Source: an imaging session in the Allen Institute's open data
# A twitch amplifies the picture, a longer movement changes it: upper visual cortex in a mouse that mostly sat still

This mouse hardly ran. In 76 minutes of watching films she exceeded 5 cm/s only 2% of the time. But nearly three times a minute she twitched, rocking the wheel under her by a millimetre or two, and her visual cortex registered it. Within 0.2 seconds the activity of its upper-layer excitatory neurons, judged by clear calcium transients, almost doubled. A second later it sank well below normal.

The extra activity was largely visual. A twitch amplified whatever the film was already making the neurons do. Longer movements had a different effect: they brought neurons in at moments of the film they normally ignored. Either change could have begun in the brain or in the eye.

## The circuit and the experiment

Layer 2/3 of the primary visual cortex receives visual signals from layer 4 and the thalamus and passes its own version to other cortical areas. Its excitatory neurons fire rarely, held back by local inhibition. They also receive news of the animal's state, through long-range connections and through axons that release acetylcholine and noradrenaline. Because so many neurons sit below firing threshold, a small change in these inputs can alter which ones respond.

The mouse was a 16-week-old female whose Cux2-expressing excitatory neurons, the class that fills the upper layers, made the calcium indicator GCaMP6f. A two-photon microscope imaged eight stacked planes, each 400 µm wide, from 75 to 250 µm deep, 9.5 times a second. This account covers 832 active cell bodies, with apparent duplicates removed. "Activity" means firing inferred from clear calcium transients, with each neuron scaled to its own average. It favours bursts and misses many single spikes, so its ratios are not ratios of firing rate.

The session belongs to stage 0 of a learning study and involved no task or reward. Head-fixed on a free wheel, the mouse saw 28 films once each, then one 81-second film 20 times in a row, then 27 more films once each. The films themselves were unavailable, so the features that drove each neuron are unknown. Eye and body video were also unavailable, and there were only seconds without a film, too little to describe spontaneous activity. All measurements below come from this one session; other work is named where it is used. Ranges in brackets are 95% confidence intervals.

## 1. Each neuron answers a few moments, and often misses them

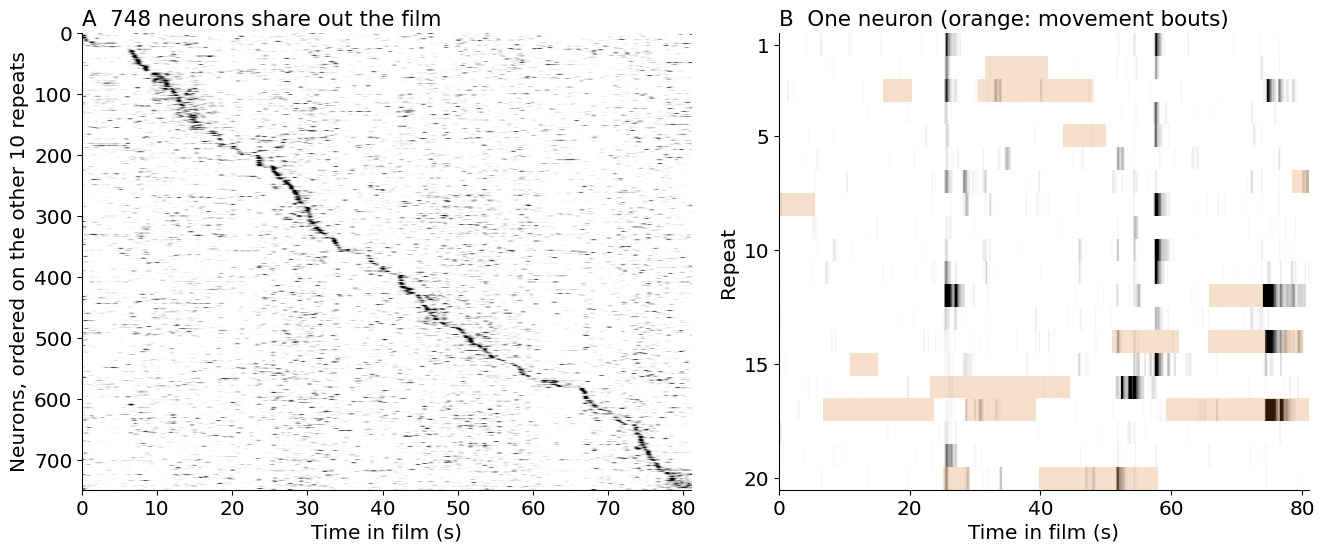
The neurons divided the repeated film among themselves (panel A; darker means more active). Of the 832, 748 (90%) followed it more consistently than chance. The share rose from 76% in the top plane to 95% in the bottom two, largely because deeper cells gave clearer signals. The typical responsive neuron packed half of its activity into 2.4 of the 81 seconds. Even at its best moment it gave a clear transient on only 35% of repeats, and just 12% of responsive neurons managed four repeats in five. In any half second, about 3% of the population was active.

Together the neurons were far more dependable. Their pattern on a single repeat identified the correct half second of the film 64% of the time, against 0.6% by chance. A random hundred of them managed 20%.

Such sparse responses are standard for this layer. They probably arise because only the strongest peaks of a neuron's input produce a burst. That would leave many near misses for the animal's state to act on. The hand-picked neuron in panel B often responded near 26 and 58 seconds. Its much larger response near 75 seconds came mainly on repeats when the mouse was moving at about that time.

## 2. A millimetre twitch brings a surge and then a lull

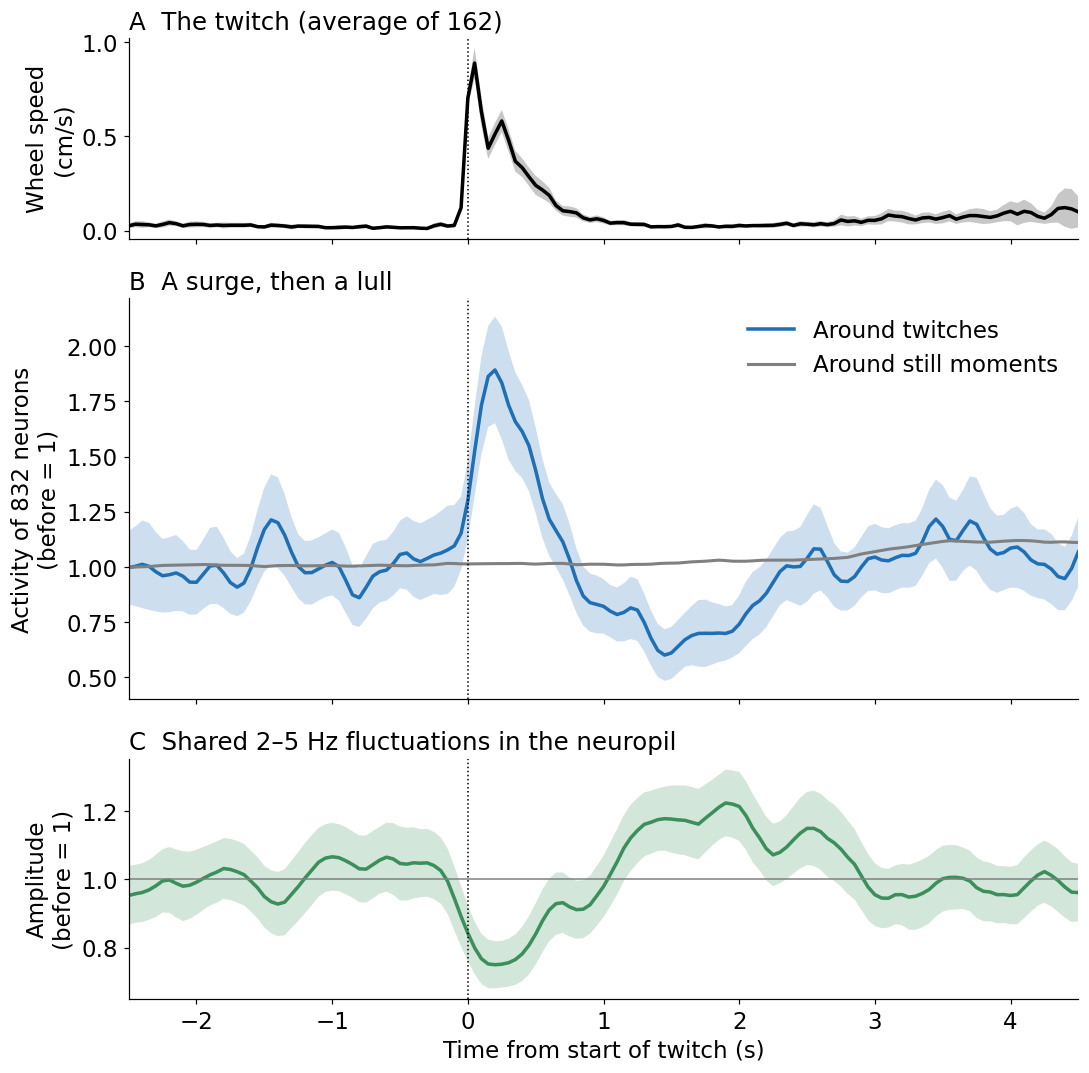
The mouse made 210 twitches, of which 162 were well separated from other movement. The typical one lasted 0.4 seconds and shifted the wheel 1.5 mm, and 84% began backwards. They did not cluster at particular moments of the repeated film, so the film does not seem to have provoked them.

Activity rose with the twitch and peaked 0.2 seconds after its start, at 1.9 times the preceding level (panel B), or 1.4 times if faint, noisier events are also counted. The switch from one film to the next produced a comparable peak, 1.6 times, with the same delay. Over the first half second of a twitch, activity averaged 1.70 times baseline (1.52–1.89). Between one and two seconds it fell to 0.71 (0.62–0.81). The two phases cancelled: over 2.5 seconds, total activity was 1.01 times baseline. An isolated twitch therefore changed the timing of activity and left the total about the same. None of 1,000 sets of comparable still moments produced either phase.

Both phases appeared at all eight depths and in all three parts of the session. The surge was widely shared. Few neurons showed it convincingly on their own, but the remainder together still rose by about half.

A twitch can shake the brain under the microscope. Average brightness cannot rule this out, since it rose by the same 1.3% in cell bodies and in the neuropil, the mesh of axons and dendrites between them. But the surge was strongest for the largest transients, which began 1.75 times as often as usual and had the fast rise and slower decay of real firing. Shaking should dim cells as well as brighten them, yet twitches contained about a thousand such transients and no dips of that size.

The lull was not exhaustion of the neurons that had just fired. It was equally deep in neurons that stayed silent through the twitch, and bigger surges did not bring deeper lulls. That points to a change across the network, such as delayed inhibition or a withdrawal of shared drive. It was, however, the more fragile phase. It was weaker after the larger twitches, and it disappeared from the repeated film's average when longer and clustered fidgets were included. Further movement probably fills it in.

## 3. The twitch multiplies the response to the film

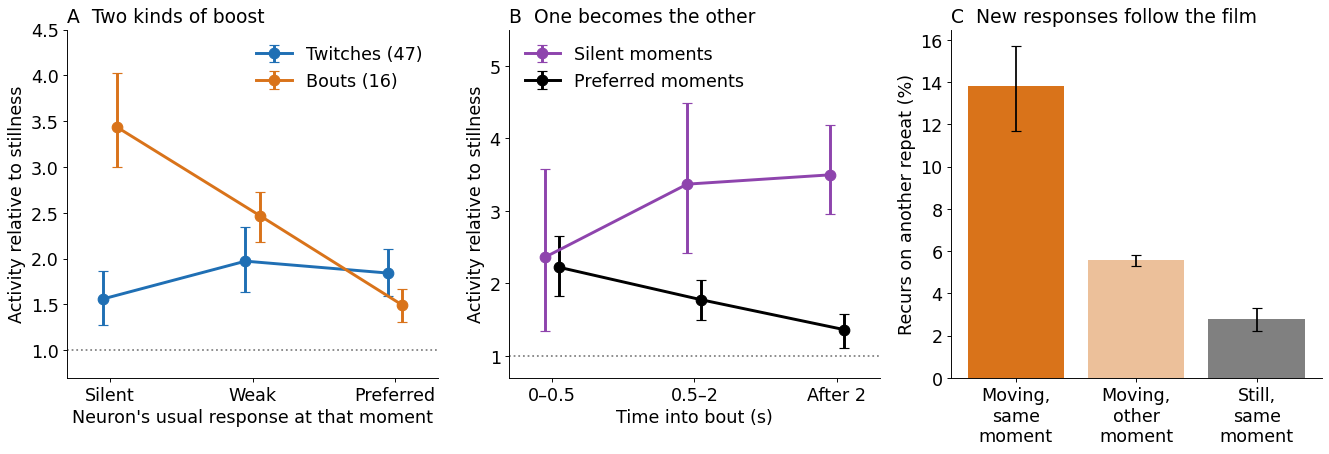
A movement signal could add its own activity regardless of the scene, or it could scale the visual response. The repeated film separates these, because other repeats show what each neuron does at the same moment when the mouse is still. A neuron's preferred moments, when it usually reached at least five times its average, made up 5% of the film and held 53% of its activity. Its usually silent moments made up 82% of the film, and weak responses filled the rest.

The 47 isolated twitches during this film raised all three kinds of moment by a similar factor (panel A, blue). Activity grew 1.8-fold at preferred moments (1.6–2.1), 2.0-fold at weak ones and 1.6-fold at silent ones (1.3–1.9). As a result, 56% of the added activity fell in the preferred 5% of the time. Activity added blindly would have landed mostly in the silent stretches.

The population's message survived. During twitches it identified the moment of the film 79% of the time, against 68% for the same moments in stillness, though there were too few twitches to be sure of an improvement.

One possible mechanism is a brief, widespread rise in excitability that matters most to neurons already pushed near threshold by the scene. This need not involve true multiplication at synapses, because a uniform push passed through a firing threshold can look the same. Axons carrying acetylcholine and noradrenaline are known to track even whisker movements across the cortex (Collins and colleagues, eLife, 2023), which makes them candidates. A blink or small eye movement could also do it, by refreshing the retinal image and exciting the same neurons again.

The result differs from a large survey that included this mouse line. It found that fidgets excited or suppressed nearly half of visual cortical neurons while barely altering their responses to gratings (Ramadan and colleagues, eNeuro, 2022). Those fidgets were identified on video and may be different events. An effect that reverses within a second would also be easy to lose in a longer average.

## 4. Sustained movement brings in new responses

The mouse also made 49 bouts of movement longer than three seconds. They typically lasted 10 seconds and filled 12% of the session. Only 15 carried her more than 10 cm forward; in the others she mostly rocked the wheel in place, perhaps grooming. Activity was 2.3 times its still level during bouts: 2.6 times when she travelled and 2.0 times when she did not. A third of the neurons produced their largest transient of the session in a bout.

The change went almost entirely one way. Bouts reliably excited 43% of neurons and suppressed only 0.5%, although suppression is hard to detect in cells that fire so rarely. The middle 80% of neurons ranged from 0.9 to 4.8 times their still activity. These differences were moderately repeatable between separate sets of bouts (correlation 0.36). The upper and lower four planes gained about equally.

Unlike twitches, the 16 bouts during the repeated film put most of their extra activity into moments a neuron usually ignored (panel A, orange). Activity rose 3.4-fold at silent moments (3.0–4.0) but only 1.5-fold at preferred ones (1.3–1.7). All 16 bouts showed this ordering, whether the mouse travelled or not. Silent moments received 55% of the added activity and preferred moments 20%. The old preferences still stood: second for second, preferred moments remained about ten times as active as silent ones.

With faint, noisier events included, the two factors were nearly equal, 1.5 and 1.4. Even then, silent moments took more than half of the added activity in bouts, against about a sixth in twitches.

The difference developed as the movement went on (panel B). In its first half second a bout resembled a twitch, raising preferred and silent moments 2.2-fold and 2.4-fold. After two seconds the factors were 1.4 and 3.5. Bouts were also more vigorous than twitches, but their slowest stretches showed the same imbalance. The larger early boost at preferred moments argues against those responses simply having reached the indicator's ceiling.

The new responses were at least partly visual (panel C). When a neuron fired during a bout at a moment it ignored in stillness, it fired there again on 14% of other repeats on which the mouse was moving. It fired at other moments of movement 6% of the time, and at that same moment on a separate still repeat 3% of the time. Two moving repeats resembled each other more than a moving and a still repeat did (pattern correlations of 0.21 and 0.14). Judged against the usual, mostly still patterns, the population identified the moment of the film only 50% of the time during bouts, down from 68%.

One explanation is that sustained arousal uncovers visual inputs that normally stay below threshold, while inhibition catches up with the strongest responses. Other work shows that running changes several classes of inhibitory neuron in ways that depend on the stimulus, and may strengthen incoming visual drive (Dipoppa and colleagues, Neuron, 2018).

The serious rival is the eye. Head-fixed mice shift their gaze when they attempt head movements (Zahler and colleagues, eLife, 2021), and their pupils widen during locomotion. A consistent change in the retinal image would also produce new, repeatable responses. This session shows that the representation changed with movement, but it cannot establish that the change began in the cortex.

## 5. The tissue takes half a minute to settle after a bout

While the mouse sat still, the neuropil brightened and dimmed together across the imaged block, irregularly and with no preferred rhythm. Its faster fluctuations, two to five a second, owed only about 17% of their variance to the repeating film. They probably reflect the synchronized swings of input typical of quiet wakefulness.

A twitch cut their amplitude by 22%. They then rebounded to 16% above baseline, just as the cell bodies fell into their lull (panel C of the twitch figure). Bouts cut them by 34% relative to long rest, and recovery was slow. With the wheel motionless again, they were still down 26% in the first ten seconds, 16% in the next ten and 7% in the ten after that. The cell bodies also settled gradually, with activity 23% high in the first ten seconds and no clear excess after twenty.

A stationary mouse can thus have a cortex in quite different states, depending on what she did in the last half minute. The short and lasting effects recall known chemistry: brief arousals go with pulses of activity in noradrenaline axons, and locomotion with sustained activity in acetylcholine axons (Reimer and colleagues, Nature Communications, 2016). Assigning the twitch effect to the first and the bout effect to the second is a guess, since neither was measured here.

## 6. Neurons with shared preferences are scattered through the block

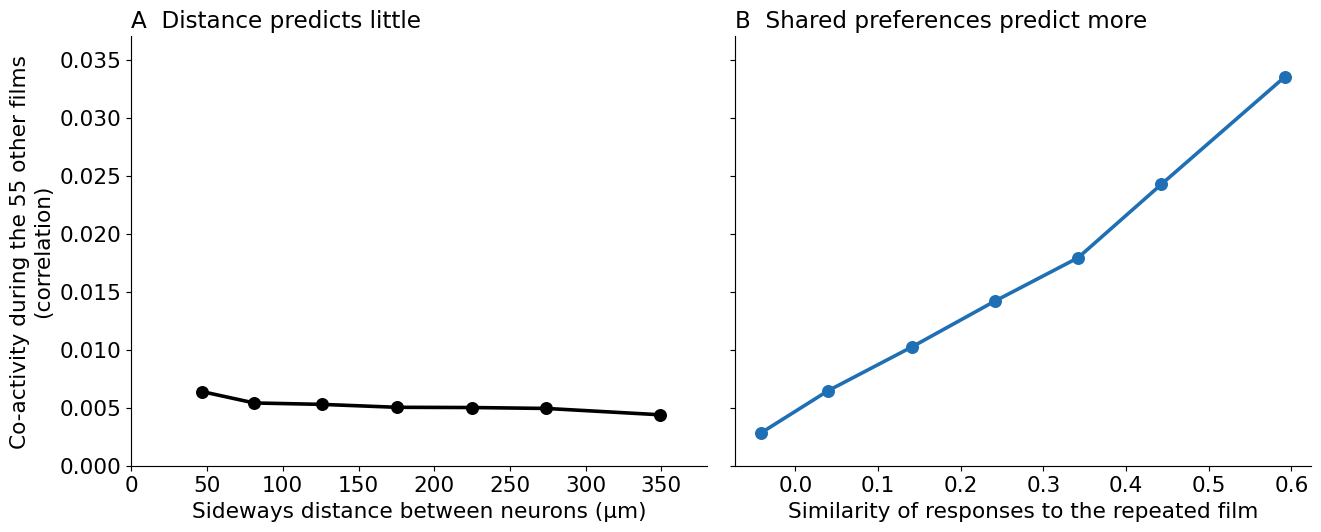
Beyond the closest 30 µm, where signals can mix optically, neighbours had hardly more in common than distant cells. For neurons in different planes, responses to the repeated film correlated at 0.013 whether they lay 30–100 µm apart sideways or more than 300 µm apart. A neuron compared with itself on other repeats scored 0.56. Co-activity during the 55 other films declined only slightly over those distances, from 0.006 to 0.004 (panel A).

Depth mattered a little. Similarity was 0.014 for neurons 25–50 µm apart vertically and 0.008 for those at least 125 µm apart. Most of that gap arose because the shallowest neurons correlated weakly with all others, so it is thin evidence for distinct sublayers.

A few pairs did share preferred moments: 1.6% correlated above 0.3, against 1.0% expected by coincidence, giving the typical neuron 12 such partners among those recorded. Partners lay a median of 201 µm apart, the same as arbitrary pairs. Their relationship carried over to the other films, where they were about four times as correlated as other pairs, 0.022 against 0.005 (panel B). They also shared more of their repeat-to-repeat fluctuations in stillness, 0.036 against 0.003 for pairs overall.

These are weak ties, but they follow function far more than position. Excitatory neurons with similar responses are known to connect preferentially (summarized by Znamenskiy and colleagues, Neuron, 2024). Such connections, or shared input from layer 4, could produce these scattered groups. Small eye movements that affect similarly tuned neurons together could also contribute.

## 7. Twenty repeats bring no clear fading

After 27 minutes of the same film, the neurons responded about as strongly as at the start. With the mouse still, activity was 0.97 of its average over the first five repeats and 0.98 over the last five. That steadiness could conceal modest adaptation, because the upper four planes brightened by 12–13% and their measured activity rose by about a third. Total activity varied more than twofold between repeats, but it tracked the time spent in movement bouts (correlation 0.93).

The pattern changed slightly. In stillness, repeats 19 or more minutes apart were 18% less alike than repeats within three minutes of each other, with the larger loss in the lower four planes. Responses to films are known to drift over weeks (Marks and Goard, Nature Communications, 2021), and it is tempting to see the beginning of that here.

The evidence does not support that reading well. The loss shrank to 8% once changes in each neuron's overall level were set aside. Those changes tracked the neuron's resting brightness against its surroundings (correlation 0.54), most closely in the lower planes, as expected if cells were slipping into or out of focus. Much of the apparent drift may therefore be optical. Slow optical change cannot explain the movement effects, which came and went within seconds.

## What this patch of cortex was doing

These neurons described each moment of a film with a small, scattered and unreliable set of active cells. Repetition changed that description little, while the mouse's own movements changed it a great deal. A twitch strengthened the current pattern for half a second, and a lull followed. Movement lasting seconds added responses that were rarely seen at rest and left the tissue altered for another half minute.

Whether the brief surge helps the mouse see is unknown, since she had nothing to report. But the typical twitch peaked at little more than 1 cm/s, slow enough to pass for rest. Some of what looks like random variability in a resting animal's visual cortex, here about 3% of the variance in summed activity, is timed to very small movements.

